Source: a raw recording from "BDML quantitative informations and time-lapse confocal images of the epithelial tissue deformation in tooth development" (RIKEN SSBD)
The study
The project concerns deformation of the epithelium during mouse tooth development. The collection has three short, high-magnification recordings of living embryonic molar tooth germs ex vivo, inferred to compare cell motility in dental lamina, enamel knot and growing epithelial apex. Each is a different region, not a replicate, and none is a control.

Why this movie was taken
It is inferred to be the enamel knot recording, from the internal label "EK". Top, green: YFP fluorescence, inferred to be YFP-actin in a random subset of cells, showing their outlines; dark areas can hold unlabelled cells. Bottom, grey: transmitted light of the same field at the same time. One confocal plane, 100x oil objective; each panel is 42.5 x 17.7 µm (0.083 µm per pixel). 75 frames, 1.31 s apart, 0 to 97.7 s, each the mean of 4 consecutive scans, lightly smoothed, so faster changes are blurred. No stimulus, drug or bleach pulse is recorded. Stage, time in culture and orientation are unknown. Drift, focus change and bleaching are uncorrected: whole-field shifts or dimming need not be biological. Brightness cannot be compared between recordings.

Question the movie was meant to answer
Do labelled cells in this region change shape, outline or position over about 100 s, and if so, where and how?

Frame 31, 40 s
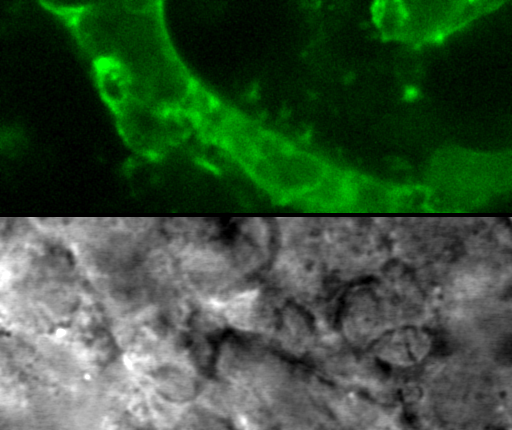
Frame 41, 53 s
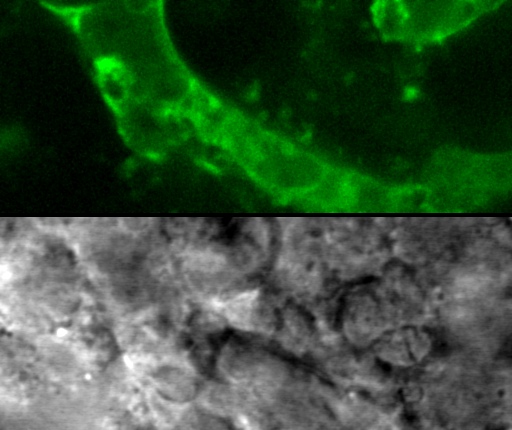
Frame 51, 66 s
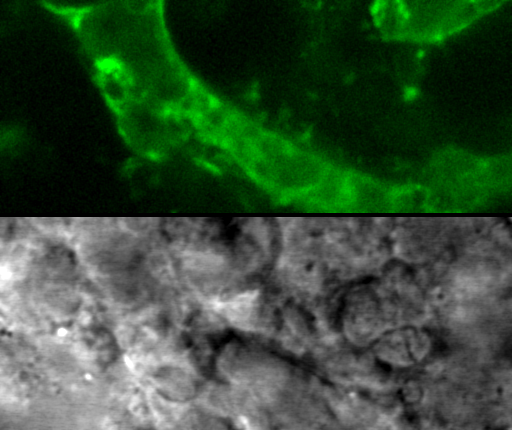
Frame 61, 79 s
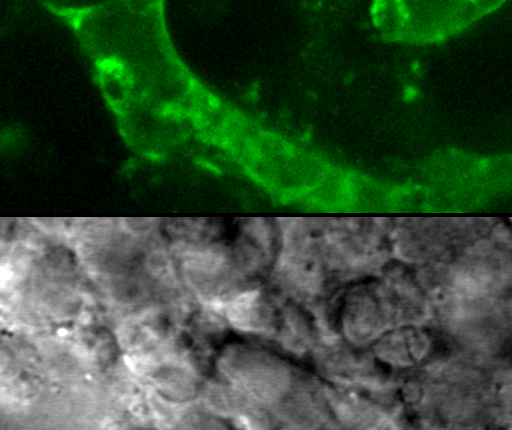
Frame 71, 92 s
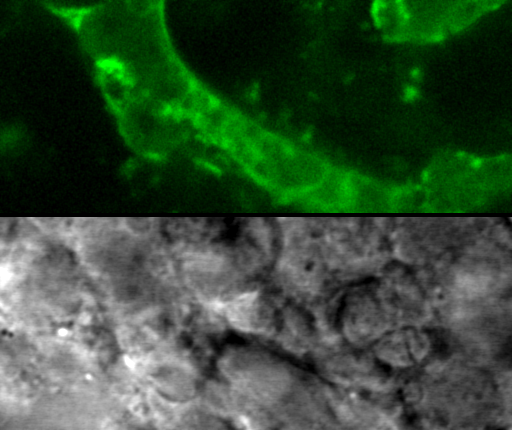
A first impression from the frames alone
An actin spot leaves the cell margin and travels toward a second, stationary actin spot. Seen: a small actin spot sits at the margin around 40-53 s, lies clearly beyond it by 66 s, is well separated by 78 s and almost touches the fixed spot at 98 s, without visibly merging. My earlier notes put the path at about 2 µm and the peak speed near 0.1 µm/s. The fixed spot and nearby unlabelled tissue stay put, so field drift cannot explain it. Inference: an actin-rich swelling or cargo carried along a thin process toward a contact site, or the tip of a protrusion extending toward a target. A process tilting through the plane could mimic this. It is the clearest directed movement in the recording.

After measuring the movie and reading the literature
One actin spot leaves a cell's edge
In one recording of a living mouse tooth germ, one small actin-labelled spot left the edge of a cell and moved about 2 micrometres in about 35 seconds towards another labelled spot that stayed still; how it moved is not known.

The mechanism tests that could be run do not settle how this spot moves, and two came out against my first reading. The spot's path is closer to a straight line from its release point to the fixed spot (rms 1.07 px) than to the faint strand seen beforehand (2.4-2.9 px), and its signal does not rise as it passes the dim bead in that strand. A membrane link, depth movement and the forces involved cannot be tested on this single-plane movie.

The movement itself is real: 1 event, in 1 of 3 movies, and 1 of 96 tracked puncta in this one. A small YFP-actin bud appears on the lower margin of the upper right cell at about 33-40 s, separates at 63-66 s, and travels towards an isolated stationary spot. It covers 2.09 µm by the end, with a smoothed peak of 0.106 µm/s, slows to about 0.04 µm/s, and ends 1.38 µm from the fixed spot's centre without visible fusion. None of 26 steps runs backwards. Field drift is about 0.1 µm in all, the fixed spot scatters by 0.02 µm, and sharpness shows no step at release. Averaging four scans blurs each frame but cannot produce a 2 µm journey.

Three mechanisms remain open. The spot may be an actin-rich swelling or clump moving on or in a thin, partly out-of-plane process (about 38%). A process may instead have let go of the margin and shortened towards an anchor at the fixed spot (about 30%): the straight path, the loss of signal beside the margin and the exponential slowing fit this, while the late peak speed, the remaining distal strand and the lack of brightening do not. Or an oblique process may have tilted locally through the plane (about 17%). Nothing shows that the fixed spot attracts or receives anything, or that either spot belongs to a given cell. The faint strand is borderline against background in most rows.

Neither other recording is a replicate: region 1 has 0 of 93 such tracks, and region 3 is confounded by whole-field motion.

The source paper, PMC5010284, presents these recordings in Fig 3A and S5 Video and describes low motility in the enamel knot; the passages read do not mention this spot. The nearest opened result, PMC8995095, reports retrograde particle movement at 20-90 nm/s along neuroepithelial protrusions. What is left as new is one outward-moving actin spot in a tooth germ, of a familiar kind and unresolved mechanism. A fast z-stack with a membrane marker would decide between the three.

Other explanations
1. A labelled process lets go of the margin and shortens towards an anchor at the fixed spot, its free end seen as a bead (about 30%). For: straight line to the fixed spot; bud stretches then parts; ridge beside the margin lost; exponential slowing fits better than a line (rms 0.078 vs 0.148 µm). Against: smoothed peak speed about 9 s after release; some ridge persists at rows 56-63 behind the spot; no signal gain.
2. Local sweep or tilt of an oblique process through the plane (about 17%). For: one plane, faint blurred strands. Against: steady size and signal; fixed spot 2 µm away does not shift. Not excluded.
3. Tip of a new or mostly out-of-plane protrusion extending from the cell (about 8%). Against: no bright link to the margin after release; for: an out-of-plane shaft would be invisible.
4. Free vesicle or debris moving by flow or diffusion (about 6%). Against: one-way straight motion; square-root-of-time fit poor (0.205 µm). Passive flow was not tested.
5. Stage drift, whole-field focus, splice, averaging or display (under 1%).

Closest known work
Nearest opened: PMC8995095 (passages), chick neuroepithelium. Particle movement along long thin apical protrusions at 20-90 nm/s, retrograde; other protrusions extend and retract at 40-80 nm/s, some at 160-180. Same: live embryonic epithelium, similar speeds. Differs: membrane GFP, movement towards the cell, visible protrusions, many cells. Left as new: one outward-moving actin spot in a tooth germ.
PMC11527427 (passages): Myo10 puncta in U2OS filopodia, median 160 nm/s initiation, 110 second-phase elongation, 110 retraction. Same speed range; differs in label and cultured cells.
PMC5741660 (passages): neuronal actin waves, base to tip, 2-3 µm/min (33-50 nm/s). Same outward direction; differs in being much larger and neuronal.
PMC7693753 (passages): filopodial tip cleavage gives actin-rich vesicles and the filopodium retracts to the cell body. Differs: here the spot moves away.
PMC2910478 (passages): lateral filopodia, weakly related.
Migrasome papers such as PMC9950420: not opened, search summaries only.

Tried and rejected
Rejected on my own test: "the spot follows the pre-existing strand" as an established fact (straight line fits better), and "the dim bead is absorbed" (no signal gain).
First tracker lost the spot at frame 69, replaced; one script crashed.
Rejected artefacts: whole-field drift or focus, repeated frames. Averaging of 4 scans blurs each frame by at most about the distance moved in 1.3 s (median 0.075 µm, largest 0.278 µm) and cannot make a spot travel 2 µm; the elongated shape also persists in slow frames (0.64-0.66 µm), so it is not only blur. Smoothing (0.7 px) and gamma were handled by undoing gamma; faint-strand contrast is still sensitive to noise and haze. Single-plane excerpting can mimic motion by local tilt and is kept as rival 2.
Fixed spot dimming (35-38%): other bright structures dim by 25-40%, so not used. Its levelling off at about 60 s, near release, is unexplained.
Transmitted light shows no process following the spot: uninformative.
Margin traces at columns 408-420 and 426-436 are unreliable. Before about frame 26 the tracker sits on the margin, so identity is uncertain.
One literature query was refused at the search limit; the literature check is incomplete.

